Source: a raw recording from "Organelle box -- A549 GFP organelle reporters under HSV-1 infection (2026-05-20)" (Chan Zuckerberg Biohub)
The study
Live human lung adenocarcinoma A549 cells, each well carrying one GFP-tagged organelle marker, are left uninfected or infected with mCherry-tagged herpes simplex virus 1 (HSV-1) at MOI 3 and imaged on a spinning-disk confocal.

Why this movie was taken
It is one of 16 infected fields (well C3) for the COG8 marker; 9 uninfected fields (well D3) are the control. The collection covers eight organelle markers; nobody chose this field for what it shows. Top left: GFP-COG8, a Golgi apparatus marker (maximum projection, which may not span the whole cell depth). Top right: label-free phase reconstructed from brightfield, one plane. Bottom left: viral mCherry, which fills infected cells, one plane. Bottom right: Hoechst (DNA), one plane. 8 frames at 0, 3, 6, 9, 12, 15, 18 and 21 h after virus addition; 0.349 µm per pixel. Fluorescence has fixed contrast, gamma 0.7, and may saturate; bleaching, drift and focus are uncorrected. Cells can move, divide or detach unseen between frames. Fields of one well may overlap and are not independent replicates.

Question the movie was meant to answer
Do the Golgi marker, cell shape, viral mCherry signal and nuclear DNA stain change over 21 h after HSV-1 is added, and if so when and in which cells?

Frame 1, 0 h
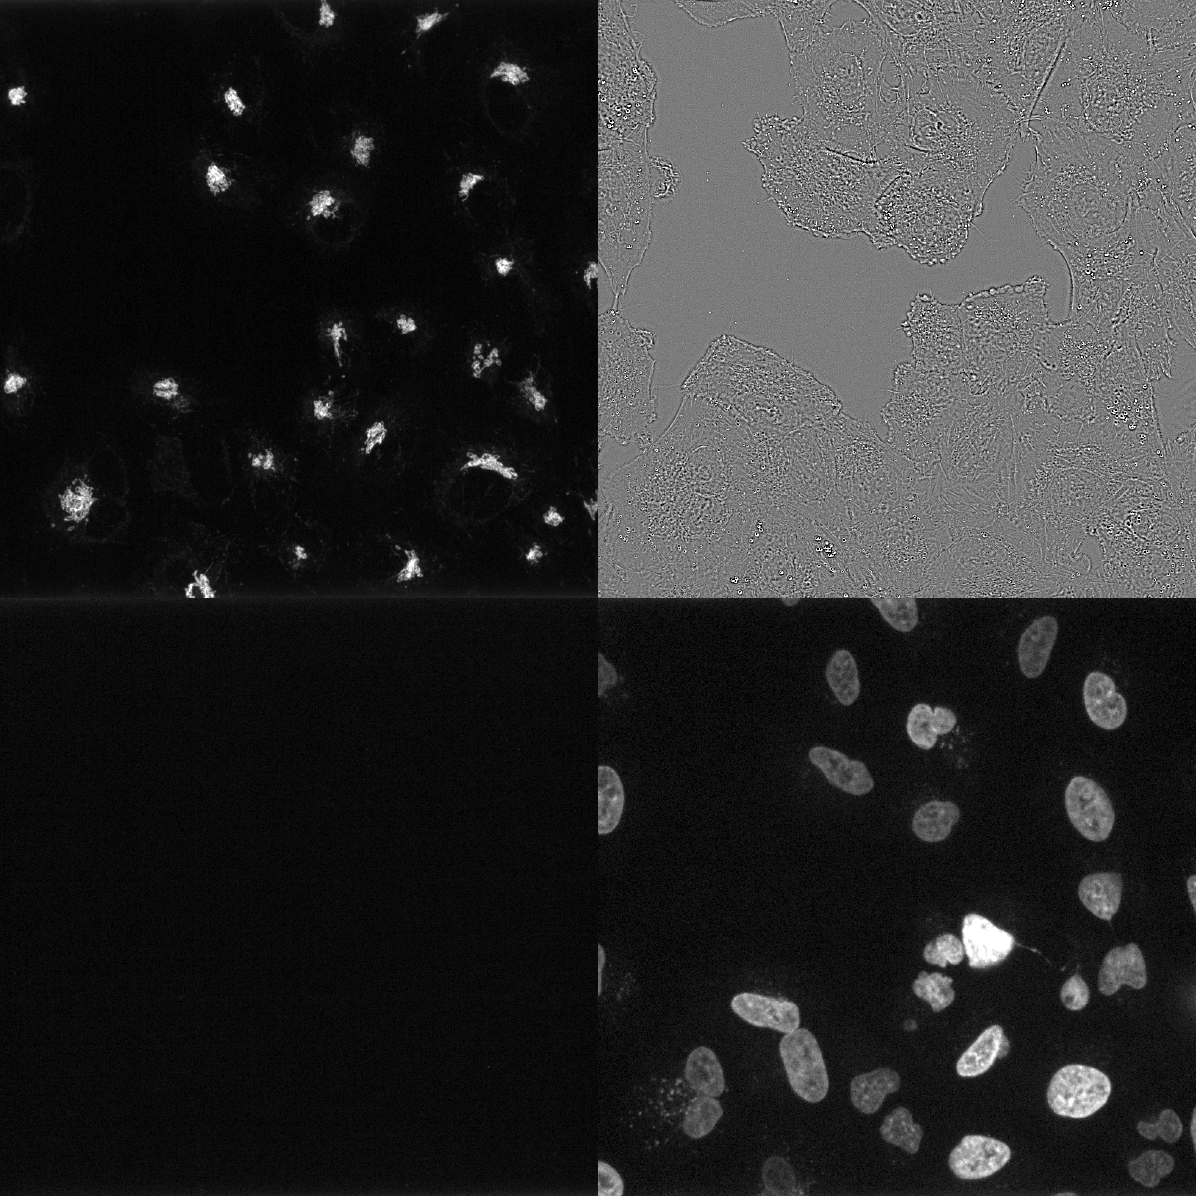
These A549 cells are flat lung epithelial cells, and GFP-COG8 reports where one subunit of their conserved oligomeric Golgi complex sits. In other work, this complex tethers vesicles that carry glycosylation enzymes back through the Golgi stacks, while microtubules and dynein hold the stacks together beside the nucleus. HSV-1 puts demands on both compartments: it transcribes and replicates its genome in the nucleus, and its capsids later acquire their final envelope from trans-Golgi or endosomal membranes. The experiment asks whether COG8-marked Golgi, cell shape and host DNA change as viral mCherry builds up.

At 0 h the cells look uninfected. Viral mCherry is at background, as expected before viral gene expression, so this cannot show which cells have taken up virus. COG8 sits mostly in one compact juxtanuclear cluster or ribbon per cell, although a few Golgi are already stretched or split into pieces, a baseline variation to remember later. The cells are well spread in cohesive sheets around a cell-free gap, with ruffled free margins. Their nuclei vary widely: most are oval with textured chromatin, several are lobed, and one very bright nucleus trails a thin DNA thread toward a small neighbour, probably a chromatin bridge from faulty division. These irregularities precede any detectable viral expression.

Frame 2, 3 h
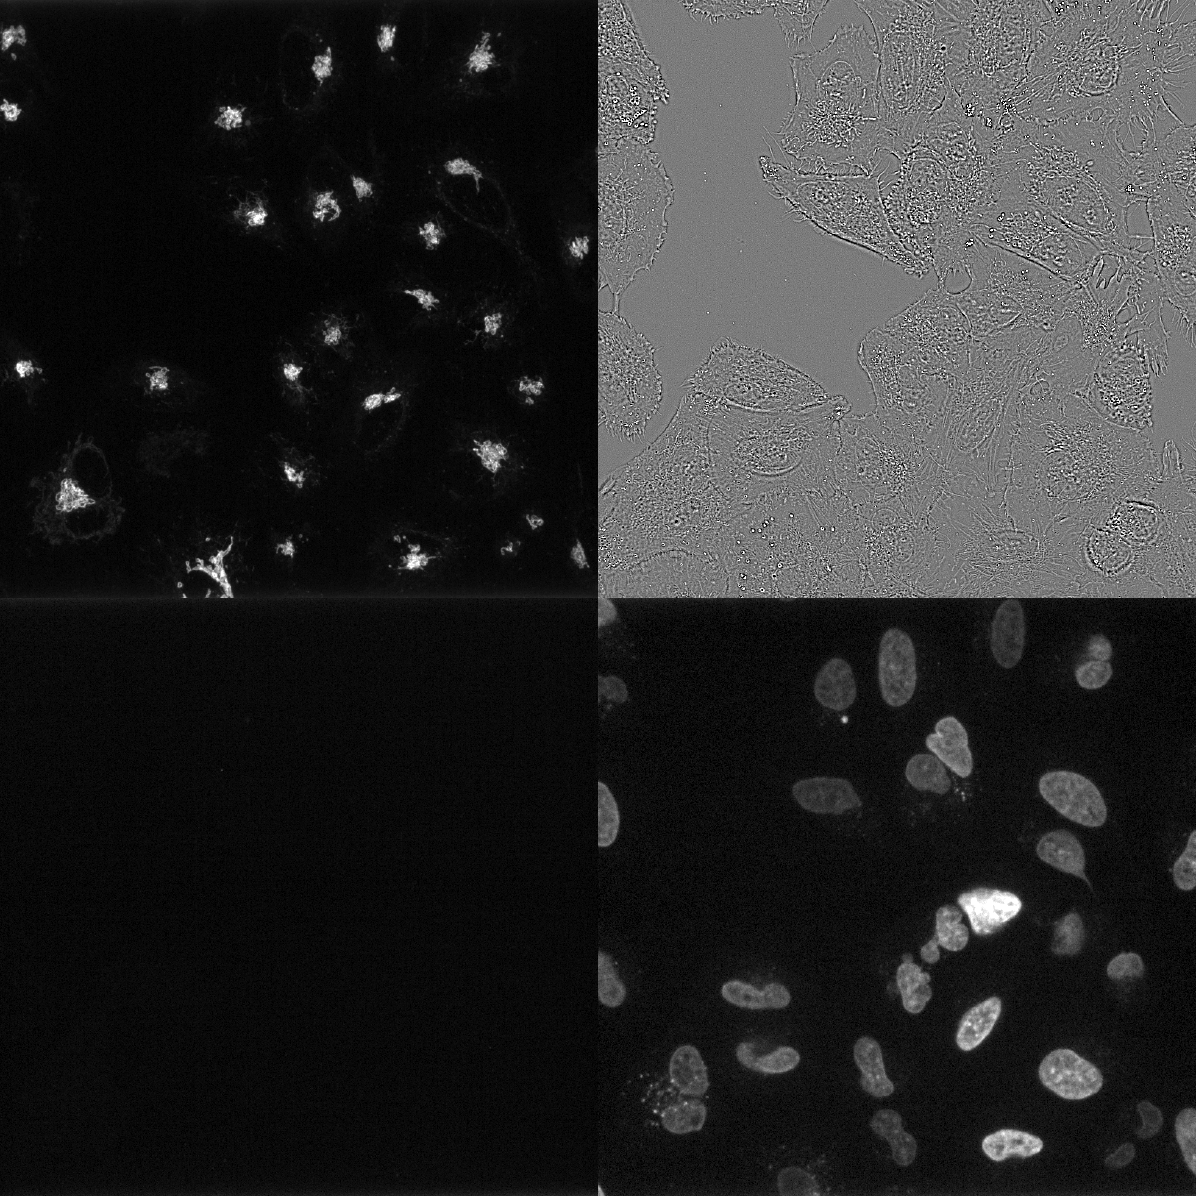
The infection is only just becoming detectable. A very faint mCherry haze already outlines the large binucleate cell at the gap's lower end and the neighbour beside it, so the earliest cells begin reporter expression by about 3 h. All other cells remain at background, which fits either early infection, with the reporter still too weak or immature to see, or cells that took up no virus. COG8 remains in compact juxtanuclear clusters, so the Golgi shows no general dispersal, even in these first cells. One scattered Golgi near the very bright nucleus may even have drawn together, if the compact one there now belongs to the same cell.

Most of the change looks like ordinary movement of adherent cells. The sheet facing the gap has rearranged and one margin has become smoother, while a pair of nuclei have gone from oval to bent. One bends around its COG8 cluster, probably under cytoskeletal tension or pressure from the Golgi and centrosome region. The DNA bridge has faded to a short faint stub beside the very bright nucleus, so it may be stretched, broken or partly out of plane. Two neighbouring cells at the sheet's far side have rounded, too few to call viral. Many nuclei stain more weakly, but uninfected nuclei fade over the same interval, so this needs no viral cause.

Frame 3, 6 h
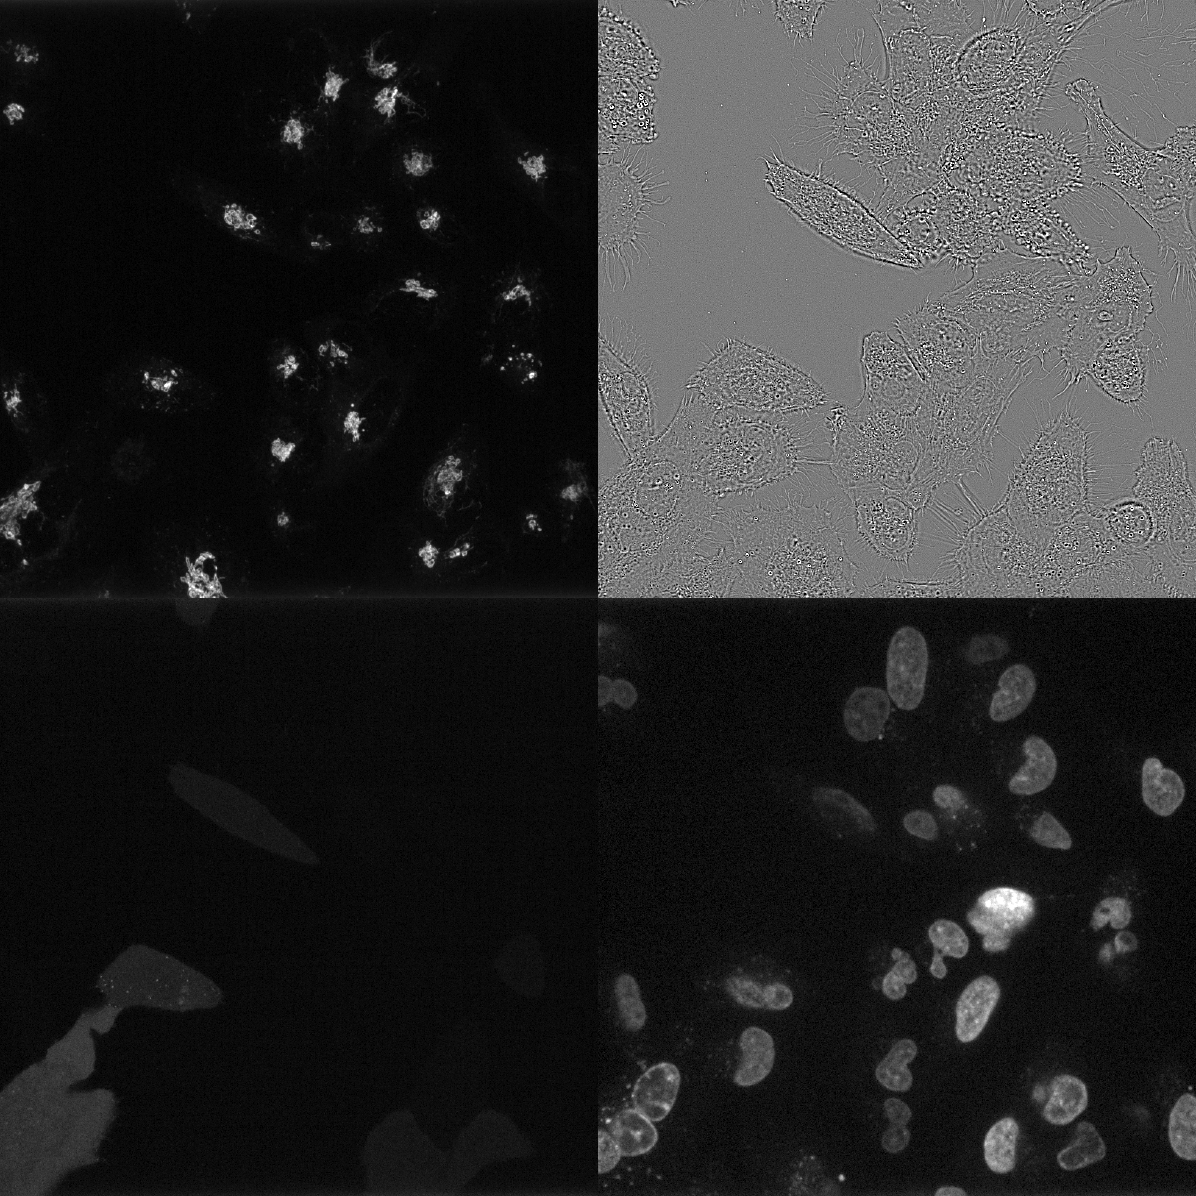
Viral gene expression is now plain in a minority of cells. mCherry rises steeply in the large, apparently binucleate cell at the gap's lower end and more weakly in its neighbour and the spindle-shaped gap-edge cell; it is barely visible in a few others. The neighbour already holds several bright mCherry puncta, perhaps aggregates or vesicles. This staggered onset probably reflects differences in virus dose and entry time, so mCherry-negative cells may still be infected.

In the brightest cell, the nuclei look larger, with DNA stain at the rim and in coarse clumps around cleared interiors. Replication compartments displacing host chromatin could explain this, though no viral marker shows them; in other cells, chromatin is pushed outward as these compartments grow (PMC6832731). Its COG8 ribbon has spread, and one faintly positive cell has COG8 in separate dots beside a lobed nucleus; most negative cells keep compact Golgi.

Many cells, including mCherry-negative ones, have pulled apart, leaving retraction fibres and new gaps: cell-free area grows from about 16% to 25%. Uninfected cells do the opposite over these hours, spreading to close their gaps, so the retraction goes with the infected well and not with culture or imaging in general. Adhesion may be weakening before the reporter shows. A faint thread still leads from the very bright nucleus, so the DNA bridge seen at 0 h has probably not fully broken.

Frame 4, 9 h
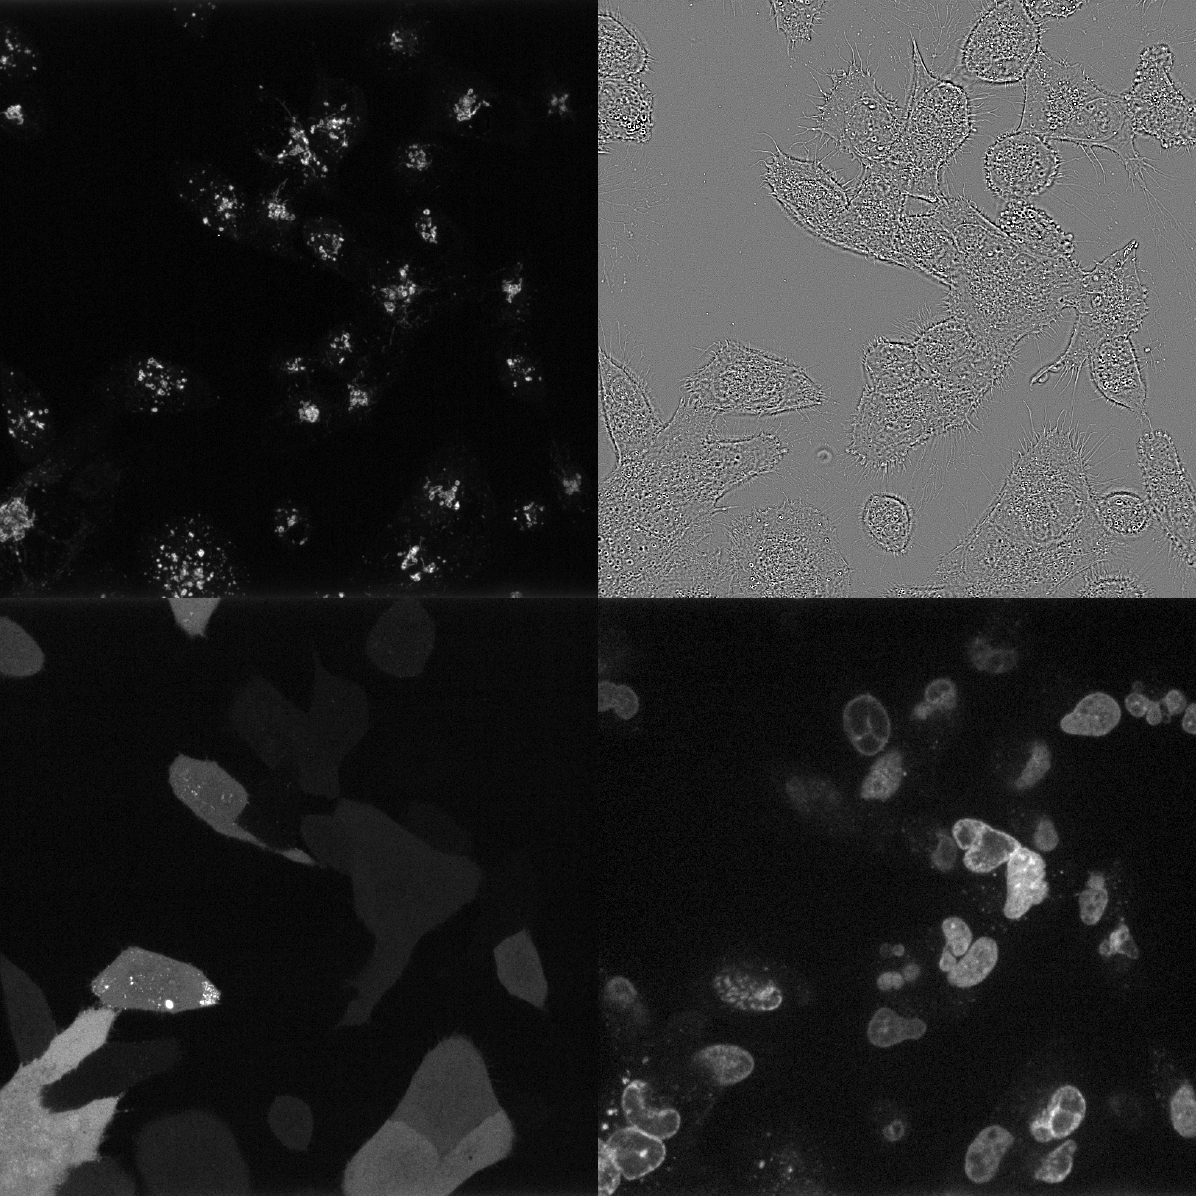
Viral gene expression has spread to most cells, and many are now reorganising their nuclei and Golgi. Earlier positive cells have brightened, and many previously negative ones now carry faint mCherry, consistent with staggered progress of the first infection. In the brightest cell's neighbour the mCherry puncta have grown brighter and gathered along its edge, perhaps aggregates or vesicles.

This neighbour's DNA has broken into coarse speckles, while a faintly positive cell has DNA stain reduced to a rim and thin internal strands. In the newly positive large central cell, one very bright nucleus has a bright rim around a cleared interior while the one beside it is still filled. Enlarging replication compartments probably push host chromatin aside, and reporter brightness does not predict how far this has gone.

COG8 has scattered into dots in the spindle-shaped cell, the neighbour and a faintly positive cell at the lower margin whose Golgi was a large ribbon at 6 h. Disrupted microtubules or altered vesicle traffic could do this; in other HSV-1-infected cells Golgi fragmentation accompanies loss of the microtubule-organising centre (PMC7948757). The brightest cell still has clustered COG8, so dispersal is not simply proportional to mCherry. Cells continue to retract and round up, including one without clear mCherry, and cell-free area reaches about 34%, while uninfected cells are by now nearly confluent.

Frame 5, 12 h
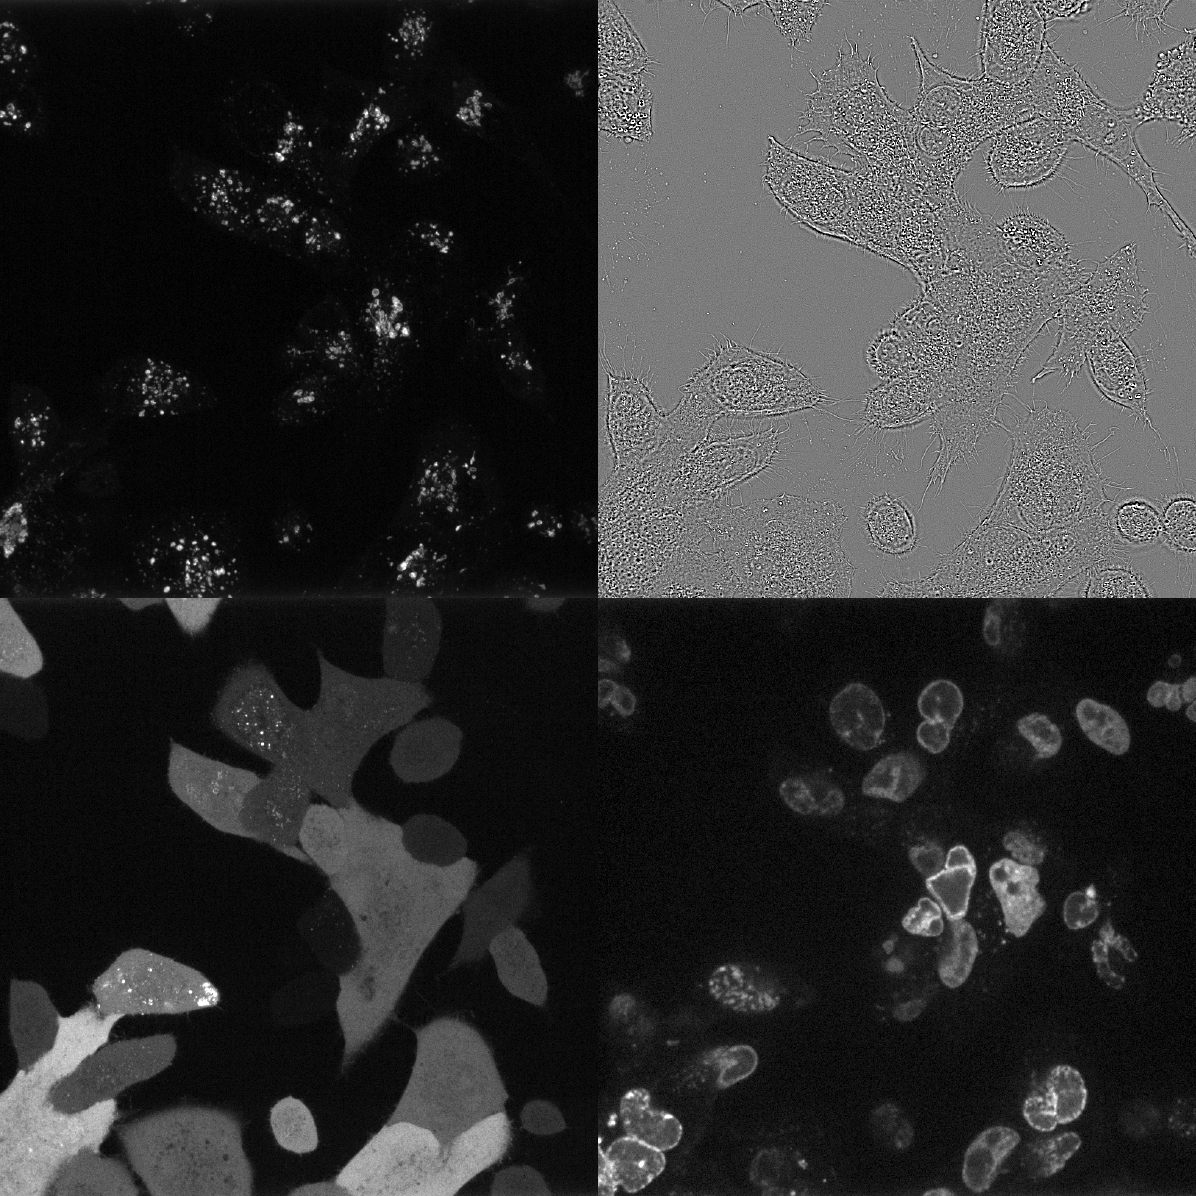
Viral gene expression is now in most cells, though a few, including an elongated cell in the upper group and a rounded one beyond it, still show none. Golgi fragmentation has become the common state. The large central cell and a small rounded cell near the lower margin rise most in mCherry, while later cells are just becoming visible. COG8 breaks from clusters into separate dots in the cells behind the spindle-shaped cell and in the large positive cell at the lower margin, although in many cells the pieces still sit close together beside the nucleus. Broken microtubule organisation or disturbed Golgi vesicle traffic remains a likely cause. The brightest cell still has clustered COG8, so scattering does not track reporter level.

More nuclei show rim-confined or hollowed DNA: the very bright central nucleus that was still filled at 9 h has acquired round dark holes, probably replication compartments. mCherry puncta appear over the nucleus in one upper cell and near COG8 in another; without knowing the tagged product, viral assemblies and aggregates are both possible.

Retraction is not uniform, as some cells have respread and regained contact. Sharp mCherry borders between neighbours argue against widespread fusion.

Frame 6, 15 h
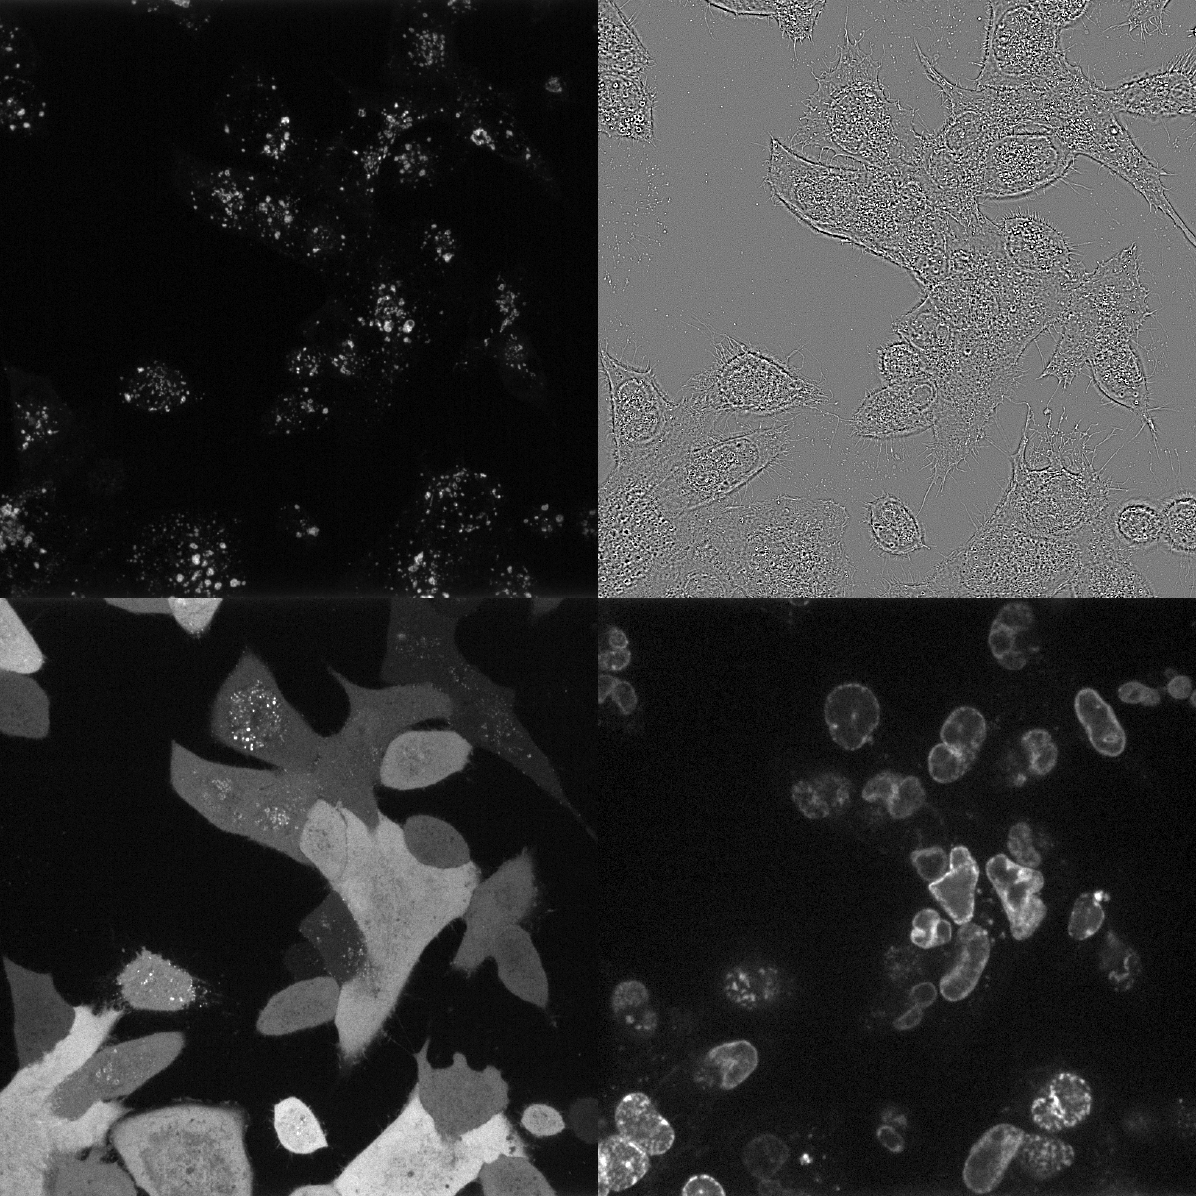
Infected cells are now in strong, late-looking viral expression, and the last clustered Golgi are coming apart. Viral mCherry climbs in the large central cell and rises faster in some late starters: an oval cell above it, and a cell below it that was barely visible at 12 h. The elongated upper-right cell, dark at 12 h, now shows mCherry too.

The sharp mCherry border inside the left-hand pair of the upper group has vanished. The dimmer cell has doubled to match its partner, and two nuclei and two COG8 clusters now lie in one evenly filled outline. This fits local fusion with mixing of cytoplasm, though the dimmer cell catching up by itself is not excluded. mCherry puncta lie close to both COG8 clusters, where viral envelopment could occur, though accumulated reporter is also possible. Elsewhere they multiply over one nucleus.

Golgi dispersal takes its largest step in this interval. COG8 in the brightest cell, long the exception, is shedding separate pieces around a remaining clump, so its Golgi was delayed, not spared. Elsewhere COG8 marks larger round bodies among fine dots, suggesting swollen or vesiculated Golgi fragments.

Host DNA is pushed further aside: the bright central nucleus hollows more broadly, and others become coarsely speckled. The puncta-bearing gap cell shrinks to about half its spread area and the large lower cell draws in its edge, both leaving fibres, but most cells remain attached.

